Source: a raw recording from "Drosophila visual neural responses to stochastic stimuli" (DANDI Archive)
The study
The authors imaged motion-detection neurons in the optic lobe of living fruit flies during visual stimulation, and altered ion channel expression in single cell types to ask how input timing affects the speed tuning of motion detection.

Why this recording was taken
It is one of many. By its label it is a genetic control (female; Mi1 driver, no manipulation). Direction-selective T4 and T5 neurons carry GCaMP6f, brighter when calcium rises; imaging is two-photon, 930 nm excitation. Left: fluorescence, fixed contrast. Right: dF/F against each pixel's 25th percentile in this clip, from -100% (black) to +955.9% (white), so no change is dark grey. The clip covers 0 to 59.69 s in 195 frames, each averaging four raw frames (about 0.31 s, taking 13 Hz as correct; the series header says 3 Hz). It is the first 780 of 12762 raw frames. The session included isolated bars, but what was shown in this clip, and when, is not stored. No scale; orientation may be rotated or mirrored. Stored frames appear motion-corrected: 587 were shifted by over 8 px, leaving black margins and possible jumps. Baselines near the edges may be unreliable. Horizontal stripes or uniform flicker are probably stray stimulus light. Bleaching was not corrected.

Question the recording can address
Does fluorescence in the T4 and T5 neurons change during this minute and, if so, where and when, as distinct from image shifts and stray light?

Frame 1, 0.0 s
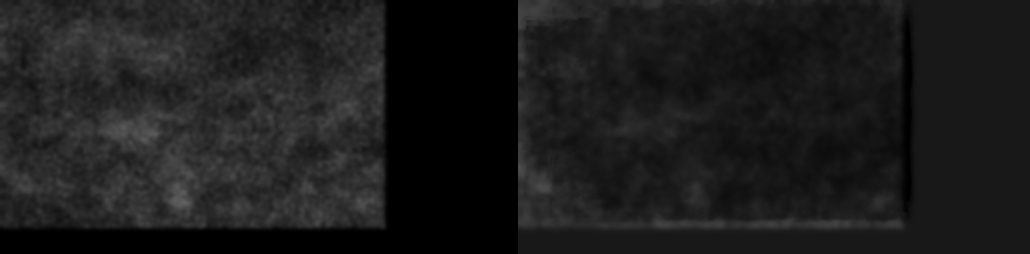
The neurons filmed here are T4 and T5, the first direction-selective cells in the fly's ON and OFF motion pathways. From other work, T4 dendrites in the medulla compare brightening at neighbouring points in visual space, with Mi1 and Tm3 supplying fast excitation and Mi4, Mi9, C3 and CT1 flanking signals. T5 does the equivalent for darkening in the lobula, using Tm cells and CT1. Both send axons to the lobula plate, where four layers each carry one preferred direction. Motion that brings the inputs together at the right delay depolarises the cell and admits calcium, which GCaMP6f reports over hundreds of milliseconds. The study alters input timing through ion channels; this Mi1-driver control leaves Mi1 unmanipulated, so it shows the unaltered circuit.

At the start the population looks quiet. GCaMP6f is dim and mottled, as expected of densely packed fine neurites, and most of the tissue sits at or slightly below its own low-percentile baseline in dF/F. A few patches are modestly brighter, which could reflect denser or thicker processes, or slightly raised resting calcium; one frame cannot separate these. Layer identity is not clear. The slightly raised values along the tissue borders coincide with motion-correction margins, so I would not read them as activity.

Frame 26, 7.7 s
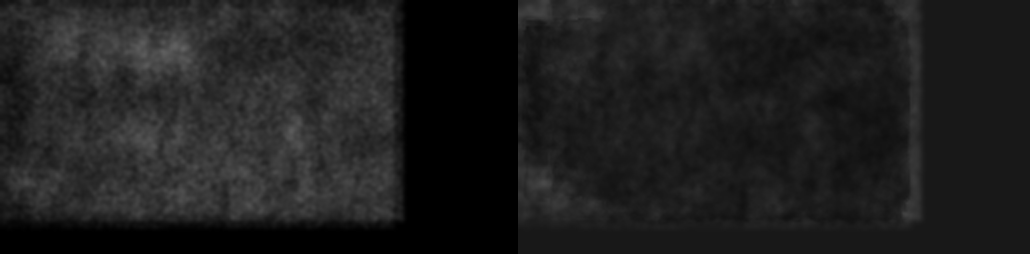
T4 and T5 neurites give two brief, local brightenings in this interval, but they do not establish a calcium response, and by 7.7 s the population is back near its low baseline. At 1.2 s obliquely running processes near one corner of the tissue stand out, with a weaker, broader rise elsewhere. They are lost at 2.5 s, partly return at 3.7 s along with a branching process nearby, and have faded by 5.2 s.

A stimulus-driven depolarisation could do this, since GCaMP6f rises and decays within about a second. However, the fine texture also changes between these moments, and at 6.5 s a dark gap lies about where the bright processes had been. That fits the brain moving in depth, carrying different neurites through the focal plane, which lateral correction cannot undo. I think movement probably contributes, perhaps on top of real activity. The patch brighter at 7.7 s barely registers in dF/F, so it is probably not a strong response.

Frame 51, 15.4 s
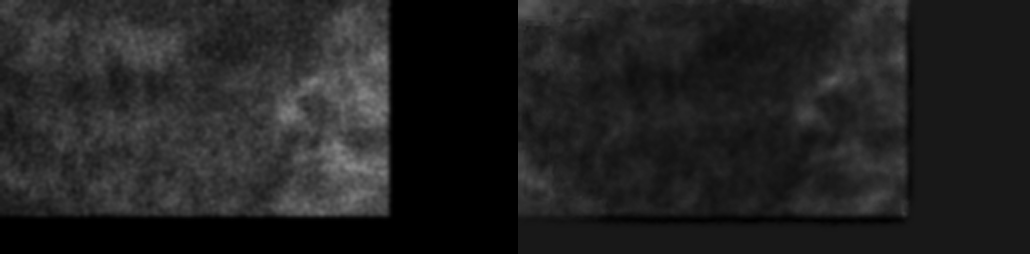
T4 and T5 neurites first brighten at several separate sites and then carry a wave of calcium right across the field. From about 8.0 s an interior patch, a patch near the tissue edge and a curved band rise; all are still visible but mostly weaker at 10.2 s. By 11.7 s the interior patch has gone and a cluster at the opposite tissue edge is intense. At 12.3 s clusters farther in take over, by 12.9 s a large granular interior cluster does, and at 13.5 s an oblique, branched process near the far side is brightest. Each site dims within about a second of the front passing, while a weaker branched focus outlasts the wave and is still faint at 15.4 s.

This fits GCaMP6f kinetics and retinotopy: neighbouring columns view neighbouring points, so a moving bar or edge should recruit them in order. The wave crosses almost the whole imaged width in about two seconds, whereas the quiet texture of the neuropil shifts by no more than a few percent of that width, so sideways slip cannot explain it. Depth movement could alter individual shapes but would not readily produce this order. Edge dF/F at 11.7 s is unreliable, but the raw rise is clear. Without stimulus records, I cannot assign preferred direction or ON/OFF pathway.

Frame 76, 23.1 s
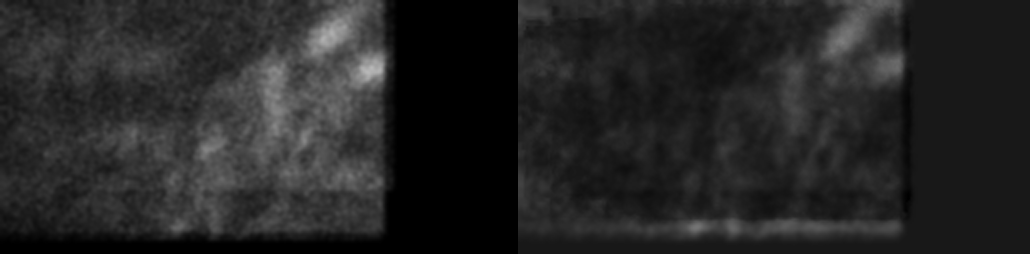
T4 and T5 neurites fall quiet and then probably respond again: from 17.8 to 20.6 s most of the population sits near baseline, and from 22.2 s two compact patches and an elongated process beside them stand clearly above it. One patch and the band of tissue around it were already slightly raised at 21.8 s. All three are bright again at 23.1 s in nearly the same places. The image offset is nearly the same at 21.8 and 23.1 s, so lateral shift alone does not explain the rise, though a change in depth still could. Local calcium entry into a few neighbouring neurites, while the rest of the neuropil stays dim, would suit a retinotopic response. No ordered spread is visible here. At 22.5 and 22.8 s the whole field darkens by roughly 40%, which reflects dilution of those averages rather than silenced neurons. The bright strip along the tissue margin has an unreliable baseline, so I give it no weight.

The branched focus persists at 16.6 s, fades at 17.8 s and weakly returns at 19.1 s. It is clearest when the image is shifted similarly, so it is probably partly structure moving through the focal plane rather than a decaying response.

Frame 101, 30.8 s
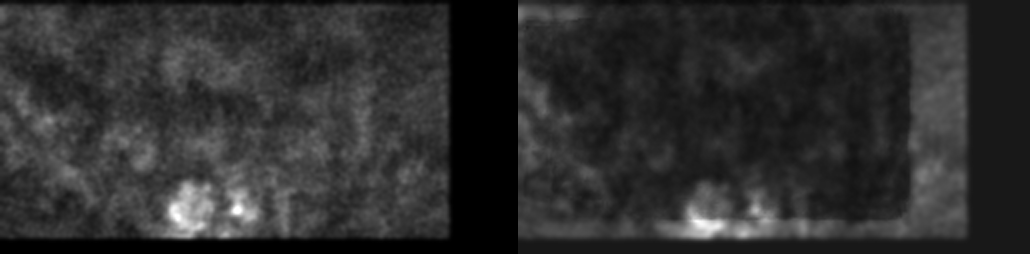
T4 and T5 neurites carry a second wave of calcium across the field, in the same direction as the one at 11.7 to 13.5 s, and then respond more locally after a lull. Foci light at the near tissue edge from about 24.0 s, granular clusters at that side dominate at 24.3 and 24.6 s, and by 25.2 s an oblique band has formed much farther across. It has an intense core at 25.5 s and reaches the far side by 25.8 s, as the starting side dims. A moving bar or edge recruiting successive columns probably explains this, because the quiet texture stays almost in place while activity crosses nearly the whole imaged width. By 27.1 s the population is dim; the image offset then nearly matches that at 24.3 s, so calcium clearance fits better than lateral shift.

Two faint foci appear at 28.3 s, one is clearly brighter by 28.9 s, its neighbour takes over near 30 s, and at 30.8 s both are intense granular clusters, possibly terminals or dendrites of neighbouring cells. The whole neuropil texture jumps sideways with them at 30.8 s, by roughly a fifth of the imaged width, so these are the same neurites re-anchored by the correction rather than activity spreading. Their raw brightening is convincing, but their dF/F lies partly on an unreliable edge baseline.

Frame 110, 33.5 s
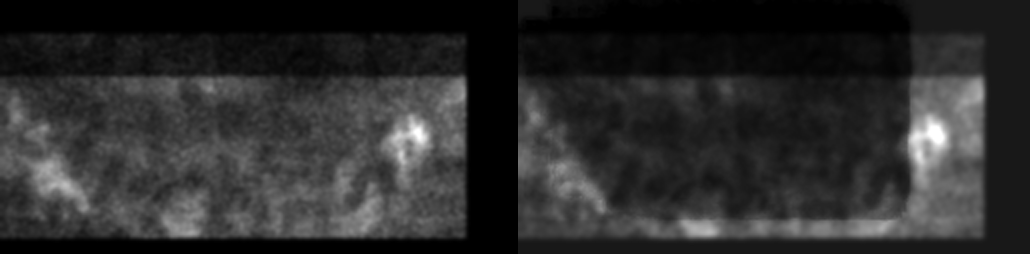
T4 and T5 neurites probably clear calcium from one group and then load it in others, with a quiet spell between. The two granular clusters keep their place and outline at 31.7 s while dimming strongly, and the population is nearly uniform by 32.6 s. A loss within one to two seconds suits pump-driven calcium removal and GCaMP6f decay.

The obliquely running process gives a useful comparison. It sharpens at 31.7 s, is faint but still traceable at 32.6 s, and is broad and bright at 33.5 s with its tapering end almost where it was. Seeing it dim in place favours changing calcium over disappearance from the focal plane, although a small depth shift could contribute. A ring-like cluster across the field appears at 33.2 s and intensifies by 33.5 s at nearly the same position. Its dF/F touches the unreliable edge, but its raw rise is clear. The abrupt dark band at 33.5 s probably comes from averaging differently shifted frames, not from silenced neurons.

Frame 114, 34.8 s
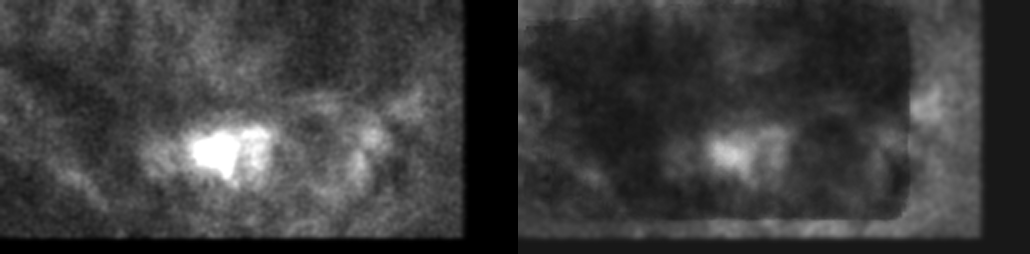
T4 and T5 neurites begin another wave of calcium, this time running in the opposite direction to the two earlier ones, as if excitation were sweeping back across the retinotopic array. The ring-like cluster is still strong at 33.8 s, and fades by 34.2 s as a group of patches lights up beside it, in tissue that was plain at 33.5 s. At 34.5 s the leading side of that group is intense. By 34.8 s the trailing patches have dimmed, that leading patch is still bright, and the tissue just ahead of it has risen strongly, so the brightest point has moved on. The rise is several-fold above baseline and well inside the reliable area.

The sideways image margin hardly changes, the oblique process keeps roughly its position while dimming, and the texture of the quieter neuropil stays nearly fixed, so lateral shift does not explain this march. A moving bar or edge recruiting successive columns probably would, though the stimulus is unrecorded. Tilted neurites passing through the focal plane could mimic it, but the overlapping rise and fall of adjacent patches nearly in place favours calcium. This direction across the tissue does not reveal the cells' preferred direction.

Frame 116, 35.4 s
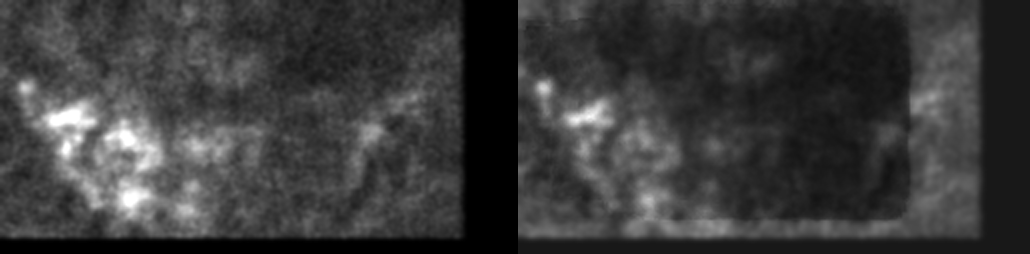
T4 and T5 neurites carry the calcium sweep onward in the same direction, each group loading as the one behind it clears. The patch that was only faintly raised at 34.8 s is brightest at 35.1 s, while its predecessor dims in place. By 35.4 s that patch has itself faded to a hollow, granular ring, and an elongated cluster, a small focus and an oblique strand farther along light up.

A smaller focus near the tissue margin appears at 35.1 s and gives way to a neighbour ahead of it by 35.4 s, so a second row seems to advance in parallel. An extended bar or edge could do this by driving several retinotopic positions together, though the rows might instead be different neurite compartments or layers.

The image margin barely moves, and the process across the field stays in place, so lateral shift is a poor explanation. The leading strand was faintly visible at 34.8 s and lost at 35.1 s, so depth movement may contribute there.

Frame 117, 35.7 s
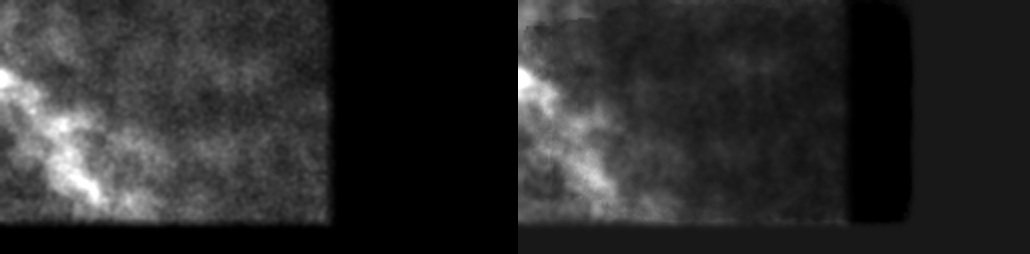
T4 and T5 neurites continue the calcium sweep to the edge of the tissue. The ring-like group and the small focus below it have largely faded, while the oblique strand ahead of them, only moderately bright at 35.4 s, now forms an intense band. The elongated cluster persists more weakly, and a bright patch appears at the tissue edge beyond the former small focus. Loading at the front with clearance behind still suits an edge or bar recruiting successive retinotopic columns, and a continuous band would fit an extended stimulus. The whole crossing, from the far side of the tissue, has taken about two seconds.

The image margin jumps greatly, yet the quiet neuropil keeps its texture in nearly the same place, so the brain movement was realigned and sideways slip does not explain the band. A small depth change could still sharpen its outline. The comparison process across the field is now outside the imaged area, so its loss says nothing about its calcium.

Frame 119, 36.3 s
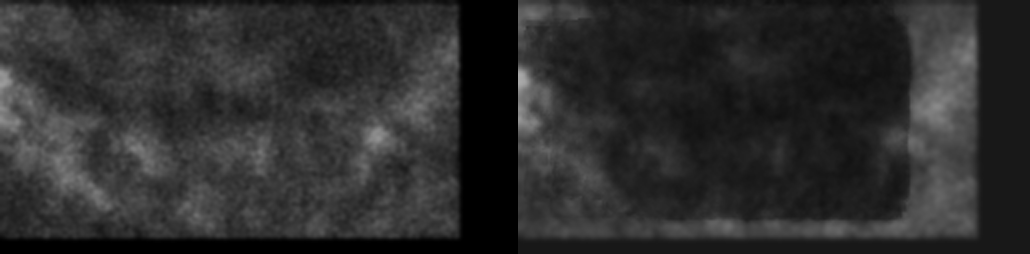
T4 and T5 neurites probably clear calcium from the oblique band at the front of the sweep. The band breaks into granular strands by 36.0 s and is only a faint trace along nearly the same course by 36.3 s, while the patch beside it at the tissue edge dims but stays raised. Loss within about 0.6 s suits calcium extrusion and GCaMP6f decay. The image margin hardly moves during the steeper half of this fall, so sideways shift does not explain it, although the changing texture leaves a depth shift possible. No comparable new front appears; the activity may have left the imaged area or ended.

Across the field, a small focus and oblique process are visible again. Their apparent rise from 36.0 s is largely uninterpretable, because blank frames diluted that average and the baseline there is unreliable.

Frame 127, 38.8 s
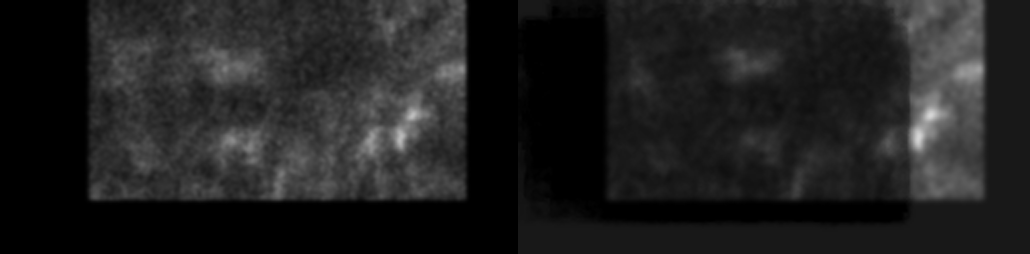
T4 and T5 neurites across the field from the spent band now probably load calcium. The small focus seen at 36.3 s gains a bright neighbour by 36.6 s, and both become intense granular lobes by 37.2 s. The outer lobe starts to weaken first, while the inner one is brightest at 38.2 s; by 38.8 s both are down by about a third or more but still clear.

The lobes hold nearly the same place despite changing margins, so lateral shift does not explain their rise. Sitting bright for over a second, longer than patches in the sweep, they could reflect slower or repeated stimulation, or neurites held in focus by a depth shift. Their raw rise is clear, but most of their dF/F is on an unreliable baseline.

In the interior, two patches are modestly brighter by 38.8 s; the upper one was faintly present throughout, so these are at most weak responses. The old band leaves only a faint trace before its site is masked.

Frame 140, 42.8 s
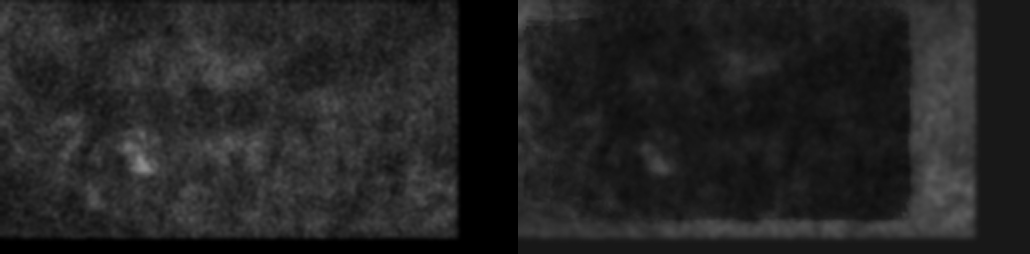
T4 and T5 neurites clear the strong calcium signal in the two lobes, then probably settle into a lull broken only by weak, local responses. The outer lobe has largely dimmed by 39.1 to 39.4 s and is lost by 40.0 s. The image margins hardly change from 39.4 s, so this fits calcium extrusion better than sideways movement, though a depth shift remains possible.

A small focus on the opposite side brightens from 39.1 s, weakens through 40.6 s, is almost lost at 41.5 and 42.2 s, and is bright again at 42.8 s in nearly the same place. Its site lies within the reliable baseline area, and its return under different image margins suggests the same neurites loading twice, perhaps from repeated stimulation, although they could also be re-entering focus. Two foci at the tissue edge also rise modestly near 41.5 s, with a faint streak across the field, and fade by 42.2 s.

The two interior patches peak modestly around 39.4 to 40.6 s and then weaken. The upper one never quite vanishes, so it probably combines resting fluorescence with a small response. No strong, ordered sweep is visible here.

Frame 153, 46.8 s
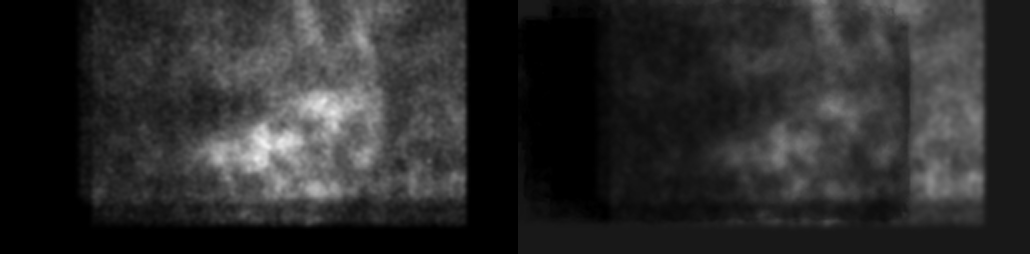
T4 and T5 neurites first finish clearing the small recurring focus, which dims through 43.4 s to a trace at 44.0 s. The image margins are unchanged, so calcium extrusion is probable. The upper interior patch then rises modestly at 44.9 s, with faint patches beside it, and all weaken by 45.5 s.

The neurites then start another strong wave of calcium. At 46.2 s a long strip, an intense focus at the tissue edge and an oblique process stand out on one side. At 46.5 s a granular cluster loads just inward of them, and by 46.8 s the brightest clusters lie farther inward, in tissue that was plain at 45.5 s, several-fold above baseline and mostly in the reliable area. This ordered advance would suit a bar or edge recruiting successive columns, and it runs the same way as the sweep at 33.8 to 35.7 s.

The brain moves repeatedly from 45.5 s, but the quiet neuropil keeps its texture within a percent or two of the field width from 46.2 to 46.8 s, so sideways slip does not explain the advance. The general rise around the clusters leaves some change in depth possible.

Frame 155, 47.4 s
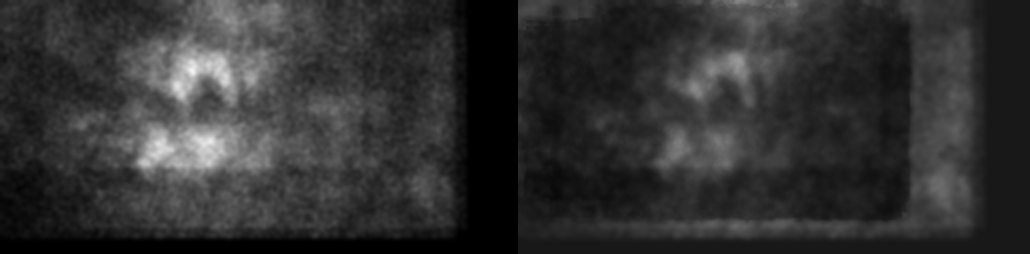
T4 and T5 neurites carry the wave onward, loading two compact groups while the broad, oblique group behind them clears, mostly within the reliable baseline area. By 47.1 s the far upper patch of that group has dimmed almost in place, while its leading end holds two intense clusters and new foci have appeared above them, in tissue that was plain at 46.8 s. By 47.4 s the upper foci have become a continuous, bright arch and the lower pair is somewhat dimmer. Neighbouring columns loading as others clear suits an extended, moving stimulus.

The lower pair keeps its spacing but sits about a tenth of the field width farther on by 47.4 s. The quiet neuropil barely moves over the same step, although the margin jumps, so this displacement is probably activity advancing to the next neurites rather than image slip. The arch and the lower pair change differently, so they may be separate rows, layers or compartments crossed by the same stimulus. A depth shift could still contribute to the arch's change of shape.

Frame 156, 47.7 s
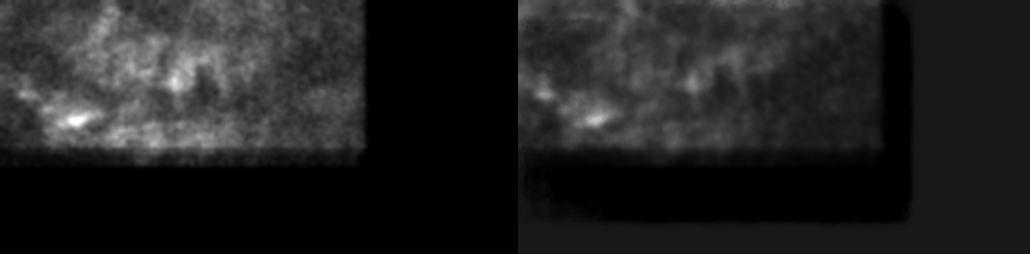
T4 and T5 neurites probably hand their calcium load on to a compact focus beyond the two bright groups. A faint spot at nearly this site at 47.4 s becomes intense by 47.7 s, several-fold above baseline within the reliable area, and a smaller focus appears farther out along the same oblique line. Meanwhile the arch dims sharply but keeps a recognisable outline almost in place. The lower pair has also lost its intense cores, though its lower part now lies at the blank margin, so its loss is less certain.

The image margin jumps greatly, yet the arch barely moves, so realignment worked and sideways slip does not explain the new focus. Neighbouring columns loading as others clear would suit a moving stimulus. However, the neuropil around the focus also brightens and changes texture, so a depth shift probably contributes. The arch's loss within 0.3 s is quick but possible for GCaMP6f decay, and defocus may add to it.

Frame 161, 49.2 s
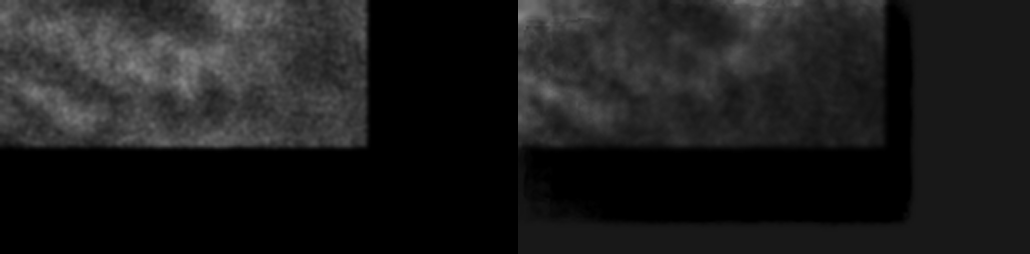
T4 and T5 neurites probably carry the calcium load outward along the oblique line, then clear it with no comparable new front. By 48.0 s the compact focus and the smaller one beyond it have given way to a continuous band, brightest toward the outer end. It drops sharply by 48.3 s, then fades more slowly to a faint trace along the same course by 49.2 s. A band that loads and decays like this resembles the one at 35.7 s and would suit an extended stimulus crossing neighbouring columns, then leaving.

The margins hardly move from 48.0 s, so sideways shift does not explain the loss. Depth movement does affect the band's form: a grainy, bent shape at 47.7, 48.3 and 48.9 s alternates with a smoother one. Yet each form dims in place when compared with itself, which favours calcium extrusion and GCaMP6f decay. The small interior arch recovers modestly by 48.6 s and weakens again, so it is at most a weak response or changing focus.

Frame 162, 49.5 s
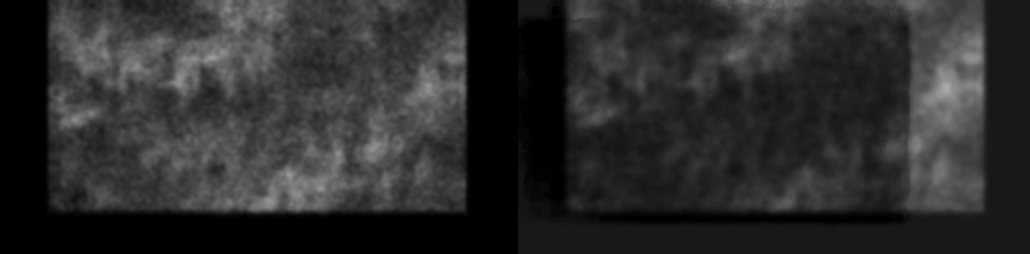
T4 and T5 neurites show no clear new calcium response in this step; the population probably stays in the lull that followed the outward band. The small interior arch keeps its place and roughly its brightness despite a very large offset change, so realignment worked, while the neuropil around it sits near or slightly below its 49.2 s level. Only a short, faint streak remains near the spent band, tilted differently from the earlier trace. Much of the band's site is now masked, so I cannot follow its decay further, and the new tilt suggests a change in depth.

The modest granular patches toward the opposite side and along the lower border lie mostly in tissue that was blank at 49.2 s. They have come into view, and when they brightened is unknown. The high dF/F strip there ends abruptly along a straight line, which marks an unreliable baseline rather than a boundary of active neurites.

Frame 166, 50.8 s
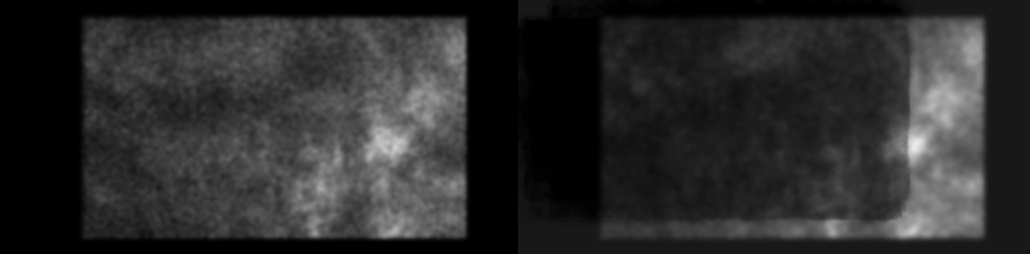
T4 and T5 neurites probably load calcium in two neighbouring clusters on the side that has recently come into view, and only afterwards does the old interior arch fade. The clusters are modest at 49.5 s and strengthen through 49.8 s; the lower one peaks near 50.2 s and the upper near 50.5 s. By 50.8 s the lower one has dimmed and the upper one remains bright. Both rise almost in place while the margins barely change between 49.8 and 50.2 s, so sideways shift does not explain it. This build-up over about a second resembles the earlier paired lobes more than a fast sweep, and could reflect slow or repeated drive.

The response is modest: where the baseline is reliable, dF/F rises only slightly, and the brightest values fall in the unreliable strip. The short streak weakens by 50.2 s, but the arch holds its brightness until then and drops by 50.8 s, when the image offset also changes. Calcium clearance could explain that drop, but the arch's neuropil loses its granular texture at the same time, so a depth shift or tilt could dim one side while brightening the other.

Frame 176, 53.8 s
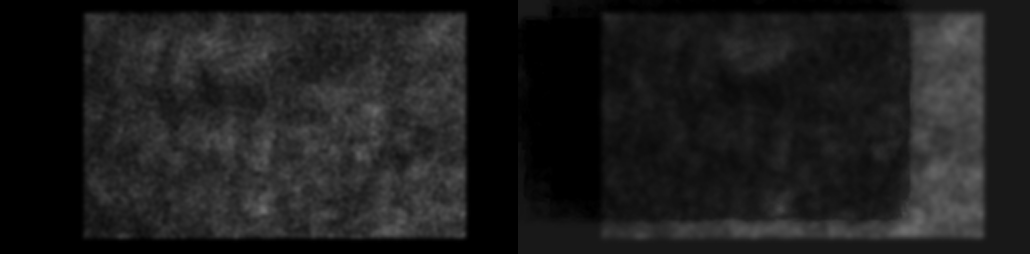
T4 and T5 neurites clear the two slowly loaded clusters, then probably give one brief, local calcium response before falling quiet again. The upper cluster stays bright through 51.4 s, dims nearly in place at 51.7 s, is a faint patch at 52.3 s and is lost by 52.9 s. The sideways margin is similar at 50.8, 51.7 and 52.9 s, so calcium extrusion explains this better than lateral shift, although the changing texture leaves a depth shift possible.

At 52.9 s a compact focus near the lower border becomes intense in tissue that was plain at 52.3 s. It dims in place by 53.2 s and leaves a trace at 53.8 s. Its upper part lies in the reliable baseline area, and this fast transient suits brief drive to a few neighbouring neurites, with no onward sweep visible.

The straight-edged brighter region at 51.4 and 51.7 s extends into the blank margin, so it probably reflects mixed frame shifts or stray light. The interior arch returns faintly, which is at most weak activity or refocusing.

